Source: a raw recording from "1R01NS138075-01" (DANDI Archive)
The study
The depositors imaged calcium activity of neurons in the anterior cingulate cortex of mice during five days of mirror exposure, and recorded behaviour, to ask which circuit mechanisms underlie mirror-induced self-directed behaviour.

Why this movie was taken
It is one of many recordings across mice and sessions, not chosen for what it shows, and may be uneventful. A freely moving adult C57BL/6J mouse (mouse05, deposited session 3) carries a head-mounted Inscopix one-photon miniature microscope. Neurons express GCaMP6f, which brightens as calcium rises. Left panel: fluorescence at one fixed contrast. Right panel: the same field, lightly smoothed, with diffuse background and each pixel's median in this clip subtracted; grey to white is above that baseline, black below it. The clip runs 0 to 59.45 s (171 frames, about 0.35 s apart, each an average of 7 raw frames taken at about 20 per second), starting 12 min into a 41 min recording. Averaging blurs fast events. No motion or bleaching correction was applied, so shifts of the field can mimic signal changes. Out-of-focus light is included. Scale is not recorded. Neither the animal's behaviour nor the times it faced the mirror are marked.

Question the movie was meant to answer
Which neurons in the field change their calcium signal during a mirror session, when, and where?

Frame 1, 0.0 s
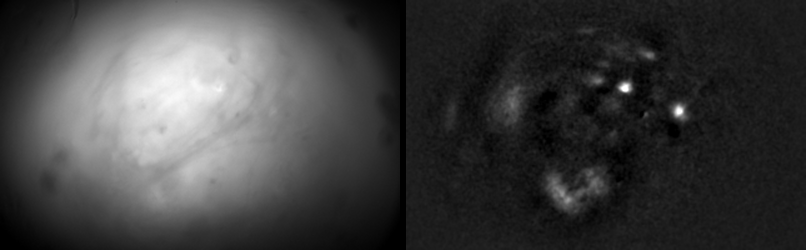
The anterior cingulate cortex is a midline frontal area where neurons combine internal state, attention and social signals and pass them to other cortical and subcortical targets. When these neurons spike, voltage-gated channels admit calcium, which binds GCaMP6f and brightens it. Pumps and buffers then clear the calcium, so the signal typically outlasts a burst by a few hundred milliseconds or more. The experiment asks which cells become active during a mirror session, but without behavioural marks, activity here cannot be tied to looking at the mirror or to self-grooming.

At this moment a few sources stand above their own clip median while most of the field is near baseline, as expected if only a small fraction of cells is strongly active at once. Two compact, intense spots are probably individual cell bodies with raised calcium. A broad horseshoe-shaped patch and a fainter patch across the field from the two spots are too diffuse to assign to single cells; they could be out-of-focus neurons and neuropil. The dark streaks crossing the raw fluorescence are probably blood vessels absorbing light. The dark patch beside the outer spot is tissue dimmer than its own clip median, so a cell there may simply be less active now than it usually is in this clip; the vessels are in register, so displacement does not explain it. One frame cannot show whether any signal is rising or decaying.

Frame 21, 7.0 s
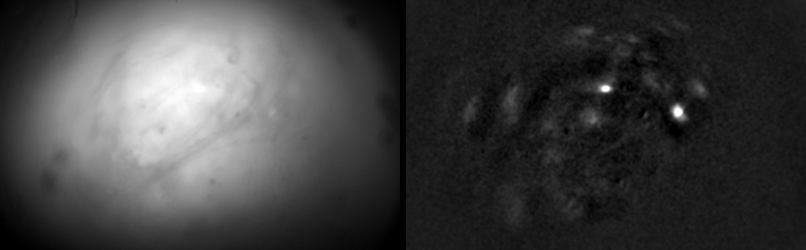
Different neurons take turns being active, rather than the whole field rising together. The inner cell that was bright at the start loses most of its signal within about 1 s, a decay compatible with a burst ending and calcium being cleared. Between it and the diffuse lateral patch, two neighbouring neurons then burst in succession. The first appears by 1.0 s, peaks near 1.7 s and wanes over the next 3 s. The second, nearly two cell widths closer to the inner cell, rises at 3.5 s, peaks near 4 s and has lost most of its signal by 5.9 s. While both are lit they merge into one elongated source. At 7.0 s, a compact source lights up beside the first inner cell's position, probably a different neuron.

The outer cell stays above baseline throughout. It dips until 2.8 s, recovers by 3.5 s and is strongest near 6 s, which suggests renewed firing; the tissue holds still over these frames, so displacement is not the cause. The horseshoe holds until about 3.5 s, then fades by 7.0 s. That slow decline suggests waning activity in several blurred cells or neuropil, but a focus or blood-flow change could contribute.

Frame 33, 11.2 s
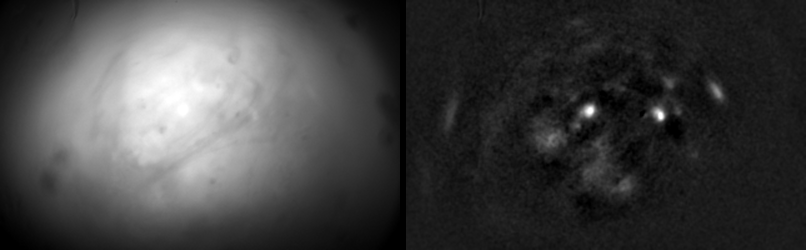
Activity passes to a mostly new set of neurons, so the cortex still shows a changing subset of active cells rather than a shared rise. The inner cell that lit up at 7.0 s stays strong until 7.7 s, then declines to a weak remnant by 10.5 s, a decay of 2-3 s that suggests tapering spiking as well as calcium clearance. The outer cell dims over the same period.

Two sources beside the inner cell rise together by 8.0 s. The farther one sits exactly where a cell peaked near 4 s, so that neuron is probably firing again. The nearer one is new, grows brighter, peaks around 8.7-9.1 s and has lost more than half its signal by 10.5 s, when another adjacent pair appears. One of that pair brightens sharply by 11.2 s while its partner dims, so these are probably separately firing neurons. A compact source also appears just inside the outer cell's position; with the vessels holding still, a newly active neighbour is likelier than movement of the same cell.

Diffuse patches deeper in the field strengthen from 10.5 s, possibly out-of-focus cells or neuropil. The streak near the outer margin may be a cell stretched by the lens edge.

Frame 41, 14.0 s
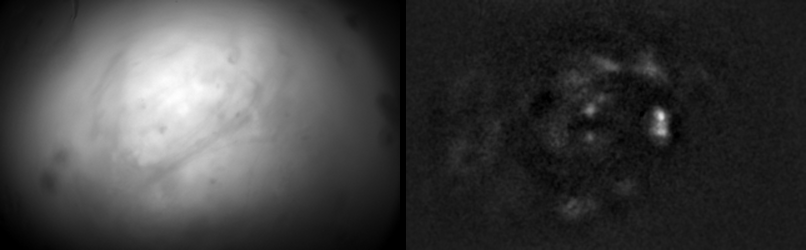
The two neurons that dominated the last moment finish their bursts at different times, and their neighbours take over. The inner cell peaks around 11.5-12.2 s, then falls to little more than a third of its peak by 14.0 s. That decline of about 2 s fits spiking that tapers while calcium is cleared. A fainter source on one side of it appears at 12.2 s, where a cell peaked near 8.7 s, and another on the opposite side is clearest at 12.9 s. Both are brief and probably separate cells, the first perhaps firing again, though scattered light can blur them together.

The cell just inside the outer position stays strong until about 13.3 s. As it dims, a second source emerges directly beside it by 13.3 s and is nearly as bright by 14.0 s. Since the first source stays in place, a newly active neighbour explains this better than movement.

The lateral and deeper diffuse patches fade while others appear, so out-of-focus activity is also changing. Small dark spots with bright edges at 12.2 s probably reflect a slight tissue shift rather than calcium changes.

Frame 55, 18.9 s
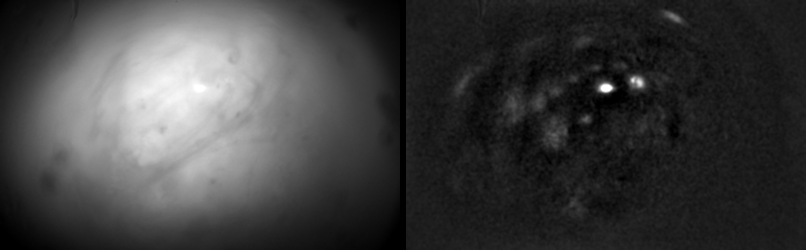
One neuron now fires far more strongly than its neighbours, ending an interval in which activity passes through several small groups of cells. Only a weak spot marks its position at 18.2 s, but by 18.5-18.9 s it stands out even in the raw fluorescence. A rise this steep and confined probably reflects a high-rate burst. It occupies the same spot as the inner cell that burst at 7.0 s, so this is probably that neuron firing again after about 8 s near baseline. The dark surround is probably from background subtraction, so it is not evidence of inhibited neighbours.

Earlier, the outer pair fades between 14.7 and 17.1 s. A cell across the field flares by 15.7 s at the site already active near 4 and 8 s, a third burst there; a neighbour joins it by 16.4 s, and both decline over the next 2 s. Two inner cells also appear at 16.4 s. One strengthens to 16.8 s while the other dims, so their firing is at least partly independent. A source beside the newest cell persists and brightens from 16.4 s, suggesting sustained spiking. The dark line splitting it could be an overlying vessel or a gap between two cells.

Fine light-dark edges at 18.2 s suggest a small tissue shift, so the faint changes then are less reliable.

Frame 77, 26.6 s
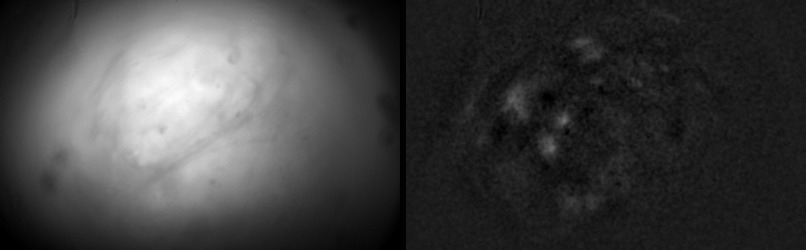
Strong bursts occur one after another in separate neurons, then the field quiets. The cell dominating at 18.9 s fades steadily and is faint by 24.1 s, a decline of about 5 s, long enough to suggest continued, tapering spiking as well as calcium clearance. A second compact neuron, near the long vessel, lights up abruptly at 19.2 s, peaks near 19.9 s, halves within about 1 s and is barely visible by 24.1 s, consistent with a shorter burst. Near the outer margin, one cell is active at 20.3 s and its neighbour overtakes it by 21.0 s, staying bright through 22.7 s.

The split source dims, then brightens again to a second peak at 23.4 s, so that site probably fires anew. Its halves change together, favouring one cell under a thin vessel, although two co-active cells remain possible. At 24.8 s a new source appears slightly offset from the first cell, probably a neighbour.

By 26.6 s most compact sources are near baseline, while blurrier, probably deeper sources persist or appear. The lateral flare at 21.3 s returns to the site that was active near 1.7 s. The tissue moves by only a tiny fraction of a cell's width here, so renewed firing is likelier than displacement, despite the adjoining dark band.

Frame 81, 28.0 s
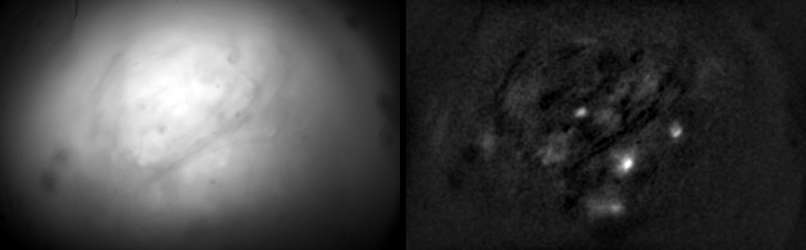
The lull ends as several separate neurons become active within about 1 s of each other, though a similar number of sites began together near 10.5 s. The sources left at 26.6 s are still weakening at 26.9 s. By 27.3 s a compact cell on one side of the long vessel has lit up; it peaks at 27.6 s and is already dimming at 28.0 s. Across the vessel, a diffuse glow at 27.3 s sharpens into an intense compact source by 28.0 s, probably one neuron firing a strong burst within light from blurred neighbours or its own processes. A cell farther out climbs more gradually over the same frames. These staggered time courses favour separate bursts, perhaps with shared input, over one field-wide change.

The lateral patch flares and fades, while a broad patch beyond the brightest cell persists and gains a compact spot. The raw field as a whole brightens by about 3% over this interval, making the vessels stand out darker. Shared neuropil activity, a focus shift or altered blood absorption could each do this, so these diffuse changes are less certain; none would light only a few compact cells.

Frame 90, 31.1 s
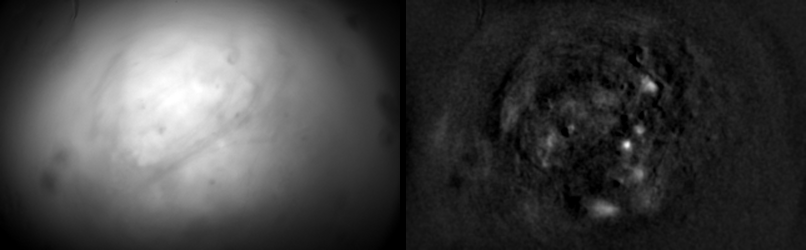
The clustered bursts wind down, then a different set of neurons becomes active. The inner cell has lost more than half its signal by 28.7 s, and the brightest cell across the vessel dims as a compact neighbour between it and the vessel appears, strongest around 29.0 s. The cell farther out peaks at 28.7 s and falls to about a third of that by 30.1 s, so these cells end their bursts independently.

By 30.1 s only blurred light remains across the vessel, while a neuron near the vessel's far end begins to brighten and stays active. An intense source then lights up by 30.4 s between the two fading sites, peaks at 30.8 s and has already dimmed at 31.1 s, consistent with a brief, strong burst. It lies within a small fraction of a cell's width of the neuron that burst beside the vessel near 20 s, so it is probably that cell firing again. At 31.1 s, weaker sources flank it and the broad patch rebrightens off-centre from its earlier spot, suggesting another blurred cell.

New light-dark edges at 30.8-31.1 s indicate a tissue shift, which makes the weak sources and small offsets less certain. The shift is less than a tenth of a cell's width, so it cannot explain the intense flare.

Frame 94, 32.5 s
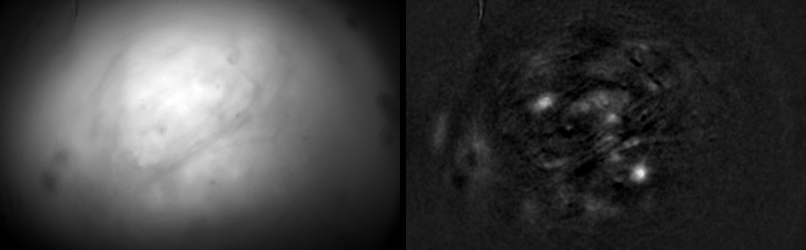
Activity moves across the long vessel to a row of three neurons or small clusters, while a cell left behind fires again. The nearest member of the row appears at 31.5 s and peaks at 31.8 s. The middle one, elongated enough to hold two cells, is most compact at 32.2 s, and the farthest strengthens at 32.5 s as the other two dim. Their onsets overlap but their peaks are staggered, which fits partly shared input with separate firing, though three peaks are too few to show a true sequence.

The neuron that flared at 30.8 s declines to a small remnant by 32.2 s. Its weaker flanking neighbour brightens at 31.5 s, dims, then surges at 32.5 s to become the strongest source. This same-site return supports a real neuron firing a second, stronger burst, easing the earlier doubt about that source. The cell near the vessel's far end and the broad patch both fade.

Paired light-dark streaks along the vessels at 32.5 s indicate tissue shift, so faint signals there are unreliable.

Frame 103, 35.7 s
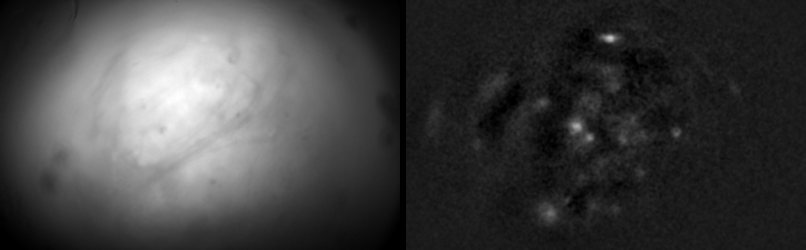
Two strong bursts wind down while a looser group of neurons becomes active, so activity spreads over more cells, most of them weaker. The neuron that surged at 32.5 s holds to 32.9 s, then falls to a small remnant by 35.0 s. The farthest cell of the row across the vessel stays strong until 33.6 s and declines more slowly, so the two burst on separate schedules.

By 34.3 s, several compact sources around the fading cell and one farther out have appeared within about 0.7 s. The one farther out sits where a cell burst around 28-29 s, so it is probably the same neuron firing again. Vessel-edge streaks have largely cleared by then, so separate neurons firing is likelier than a sideways tissue shift; whether they share input or start close together by chance is open. Most dim by 35.0 s, suggesting brief, modest bursts.

Across the vessel, one cell sharpens at 35.0 s, and by 35.7 s a brighter neighbour joins it while the first stays in place. Another neuron flares near the margin, its flattened shape probably lens distortion. The paired bright and dark lateral bands could reflect a shift or focus change.

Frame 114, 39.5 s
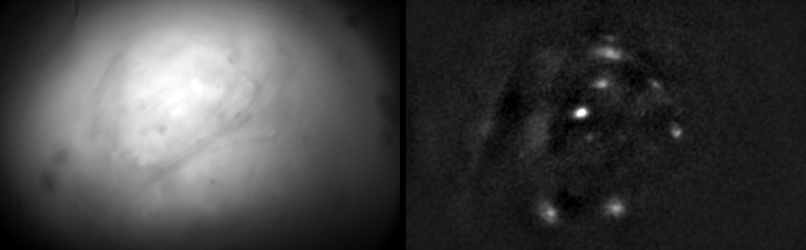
Strong activity passes from the field's edge back to its centre as separate neurons burst in turn. The marginal cell peaks around 36.4 s and tapers over about 3 s, while the central pair is largely gone by 37.1 s. By then several sources toward the vessel's far end have brightened within about 0.7 s, perhaps through shared input. The cell just beyond that end, already active near 28.7 and 34.6 s and only a faint ring at 35.7 s, surges by 37.8 s until it shows in the raw fluorescence, then declines after 38.1 s, probably its strongest burst so far. The narrow streak beside it may be a cell stretched by the lens, but dark lines nearby at 36.4 s leave a shift contribution possible for that streak.

A central neuron starts at 38.1 s, is intense by 38.8 s and stays so at 39.5 s, suggesting sustained spiking. It lies at the position of the inner cell that peaked at 27.6 s, probably the same neuron firing harder. Across the long vessel, one cell remains active throughout, while its partner, at the spot that brightened in the broad patch near 28 s, appears by 37.8 s, dips, then strengthens, consistent with renewed firing. A new source beside the fading marginal cell is probably a neighbour, but the broad lateral bands again suggest shift or focus change.

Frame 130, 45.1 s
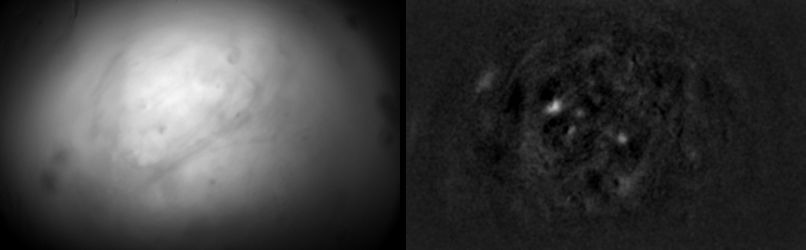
Two strongly active neurons renew their bursts and then wind down, leaving a few smaller sources. The central neuron dims to about half by 40.6 s, returns to nearly its earlier strength by 40.9-41.3 s and stays strong to about 43 s, then falls to a faint remnant by 45.1 s. A second burst probably explains the return; the tissue is almost exactly in register at 40.6 s, so displacement does not account for the dip, though a focus change is harder to exclude. The cell just beyond the long vessel's far end brightens again from 40.2 s, peaks around 41.3 s and is nearly gone by 44.1 s, so the two do not simply rise and fall together. The pair across the vessel fades by 43.4 s.

Near the central neuron, a compact source appears by 42.7 s and peaks at 43.0 s. By 44.1 s a neighbour shines beside it, at a spot that was also lit near 37 s; the neighbour peaks at 44.4 s and only it stays clear at 45.1 s, suggesting separate cells firing in overlapping bursts. Another source lights up by 44.8 s, but dark patches and renewed edges around it leave a shift or focus contribution possible, as they do for the lateral patches.

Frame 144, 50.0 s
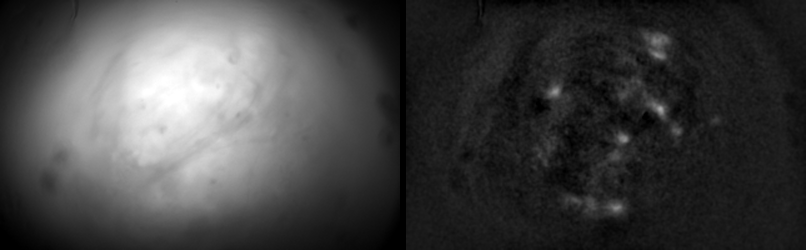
Activity rises in several separated places, partly subsides, then returns through a partly different set of neurons. By 46.9 s, a source near the long vessel's far end, one across the field and one near the outer margin are strong together. The first two lose about half their signal by 48.3 s, while the marginal one stays bright, so they rise together but do not end together. Shared input could explain the common rise. The broad lateral bands, however, appear alongside dark borders as the fine edges of 45.1 s blur, so a focus or tissue shift probably contributes, especially to those bands.

The clearest neuronal event is beside the long vessel. A compact cell visible at 45.1 s is lost by 46.9 s, reappears faintly at 47.6 s, climbs to a peak near 49.3 s and is dimmer by 50.0 s. This gradual return at the same site probably reflects renewed, building spiking.

The marginal source persists and looks split at 50.0 s, perhaps because a neighbour has joined it. At the opposite margin, faint light at 47.6 s becomes a row of sources by 50.0 s. The brightest, at one end, is at the spot active near 40 s, so that neuron is probably firing again, perhaps alongside newly recruited neighbours.

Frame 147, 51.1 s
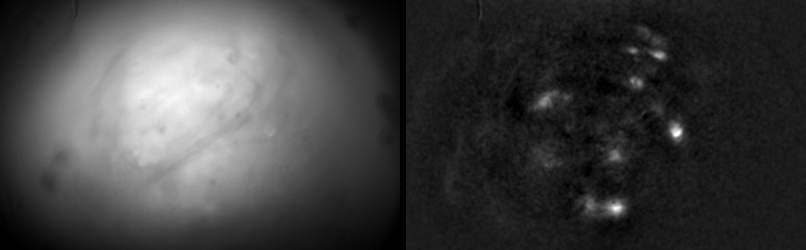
Firing hands over between close neighbours at several sites within about 1 s, so nearby cells here do not share one time course. Just beyond the long vessel's far end, a weak source at 50.0 s surges by 50.4 s and keeps brightening to 51.1 s, when it shows in the raw fluorescence, probably a sustained high-rate burst. This is the site that burst near 38 and 41 s, so the same neuron probably fires repeatedly. The adjacent source that had been brighter fades steadily over the same frames. Beside the vessel, the cell that peaked near 49.3 s is nearly gone by 50.7 s, while a softer source next to it rises by 50.4 s and persists, probably a slightly deeper neighbour.

At the split marginal site, one half brightens as the other fades, and a third source joins by 50.7 s, supporting several cells there. Across the field, the brightest end of the marginal row strengthens while its far end dims.

Between the margin and the vessel, the split source seen between about 16 and 25 s lights up again, still divided by a dark line. Laterally, the compact cell that also fired near 4 and 16 s fades while its neighbour, the far cell of the row at 32.5 s, rises; their overlap makes one diffuse patch, another handover between adjacent cells.

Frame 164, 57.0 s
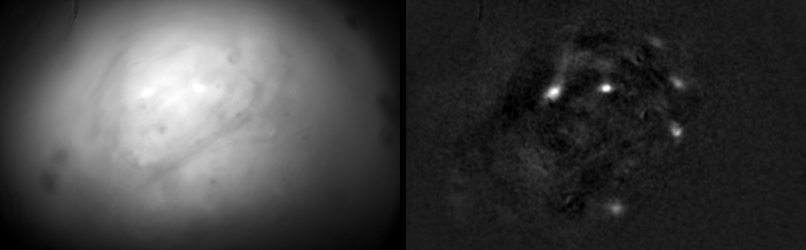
Two separate neurons begin strong bursts as the longer-lasting activity at the field's edges winds down. By 57.0 s, an intense compact cell has appeared where none stood out at 56.0 s, and another flares near the lateral patch; both show in the raw fluorescence. The compact cell is at the spot that burst near 7 and 18.9 s, and the lateral one at the spot active near 4, 8 and 16 s, so both are probably neurons firing again. The lateral cell lies nearly two cell widths inward of the source active at 53.2-54.9 s, far more than the tissue moves, so it is a neighbour rather than that source displaced.

The cell beyond the long vessel's far end and the marginal row dim together around 51.8-52.1 s, then return by 53.2 s. The lateral source dips with them. Streaks along the vessels at 53.2-53.9 s show a small tissue shift, but it is much too small to cause these dips; shared input is possible, and a focus change is not fully excluded. The two edge sites remain strong through 54.9 s, suggesting sustained or repeated spiking, and decline by 57.0 s.

A cell near the vessel's end strengthens by 53.2 s and fades by 56.0 s. Another beside the vessel, where the brightest cell of 28.0 s lay, is compact only around 54.6-54.9 s, consistent with a shorter burst, and a cell near the outer margin peaks at 55.6 s.

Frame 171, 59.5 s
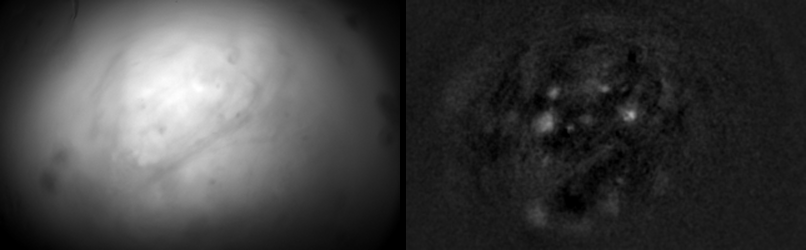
The two strong bursts peak together near 57.4 s and then wind down, while activity passes to sources beside them. The compact cell and the lateral cell both fade to weak remnants by 59.5 s, a decline of about 2 s that fits tapering spiking plus calcium clearance. Right beside the compact cell, a neighbour appears at 57.4 s, peaks at 57.7 s and is nearly gone by 59.1 s, consistent with a shorter, separate burst. It lies at the position of the inner cell that was bright at 0.0 s, so it is probably that neuron active again after nearly a minute.

Between this pair and the long vessel, a source emerges as a faint ring at 58.1 s and is strongest around 59.1 s. Its dark centre may be an overlying spot, since an edge marked that site earlier. A blurred source next to the lateral cell rises by 58.8 s and persists, probably a deeper neuron or cluster. The marginal cells fade meanwhile, but the vessel's brightening at 57.7-58.1 s and the broad mottling from 58.8 s suggest a focus or tissue shift, so the weaker changes are uncertain.

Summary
Anterior cingulate neurons admit calcium when they spike, and GCaMP6f reports it with a lag, so each bright source marks recent firing, not single spikes. Throughout this minute, small, changing subsets of cells are active while most of the field stays near baseline, and many of the same cells return. Activity passes between neighbouring cells from 7 to 14 s; the cell that lit up at 7.0 s bursts again, intensely, at 18.9 s and tapers over about 5 s, and another beside the long vessel peaks near 19.9 s. After a lull at 26.6 s, several cells start within about 1 s of each other by 28.0 s. The vessel-side neuron flares again at 30.8 s, and a different neuron beyond it surges at 32.5 s as cells across the vessel also become active. Strong bursts follow beyond the vessel's far end (38.1 and 41.3 s) and centrally (38.8-43 s). Activity near the margins and vessel dominates from 46.9 to 54.9 s. The 7.0 s cell and a lateral cell then burst again near 57.4 s and fade by 59.5 s. Sideways tissue shifts recur but stay below a tenth of a cell's width, too small to produce the compact bursts; focus changes still make diffuse and weak signals less certain.

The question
This movie answers it partly. Compact sources across the central field, on both sides of the long vessel and near the margins, change at different times. The best-supported are the inner and outer cells at 0.0 s, the inner cell at 7.0, 18.9 and 57.4 s, the vessel-side cell near 20 and 30.8 s, the pair of strong sources on opposite sides of the vessel at 32.5 s, the central neuron at 38.8-43 s, the cell beyond the vessel's far end at 28.7, 34.6, 38.1, 41.3 and 51-56 s, and the lateral cell near 4, 8, 16 and 57.4 s. Exact cell identities and counts need source extraction. Without marked mirror times or behaviour, no change can be linked to the mirror or self-directed behaviour.

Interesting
1. Close neighbours burst at different times (1.7-4, 8.7-11.2, 50.0-51.1 and 57.4-59.1 s). Sources about two cell widths apart are no more correlated over the clip than distant ones. This could mean that adjacent cells receive different inputs or carry different information. I am fairly confident of the timing differences, less so of single-cell identity, and background subtraction may lower correlation between neighbours. Two-photon imaging or source extraction would test it.

2. Separated cells sometimes start together (10.5, 27.3-28.0 and 50 s), but such clusters are no larger or commoner than when each site's bursts are shifted randomly in time. That test would have caught about six extra sites starting together, so large synchronous onsets are unlikely in this minute, while small shared inputs remain possible. Repeating it over the full 41 min, aligned to head motion and behaviour, would be stronger; silencing a candidate input would test the cause.

3. Many sites burst repeatedly: about half of some 40 compact sites rise at least twice, several at nearly the same position to within a small fraction of a cell's width, with silent gaps from a few seconds to nearly a minute. The recurring sites make a shared pool of active cells likelier than constant recruitment of new ones. I trust the repeats of the strong cells; some weaker ones may be close neighbours. Repeats could reflect a recurring internal state or action. Tracking registered cells across the session with synchronized video would test this.

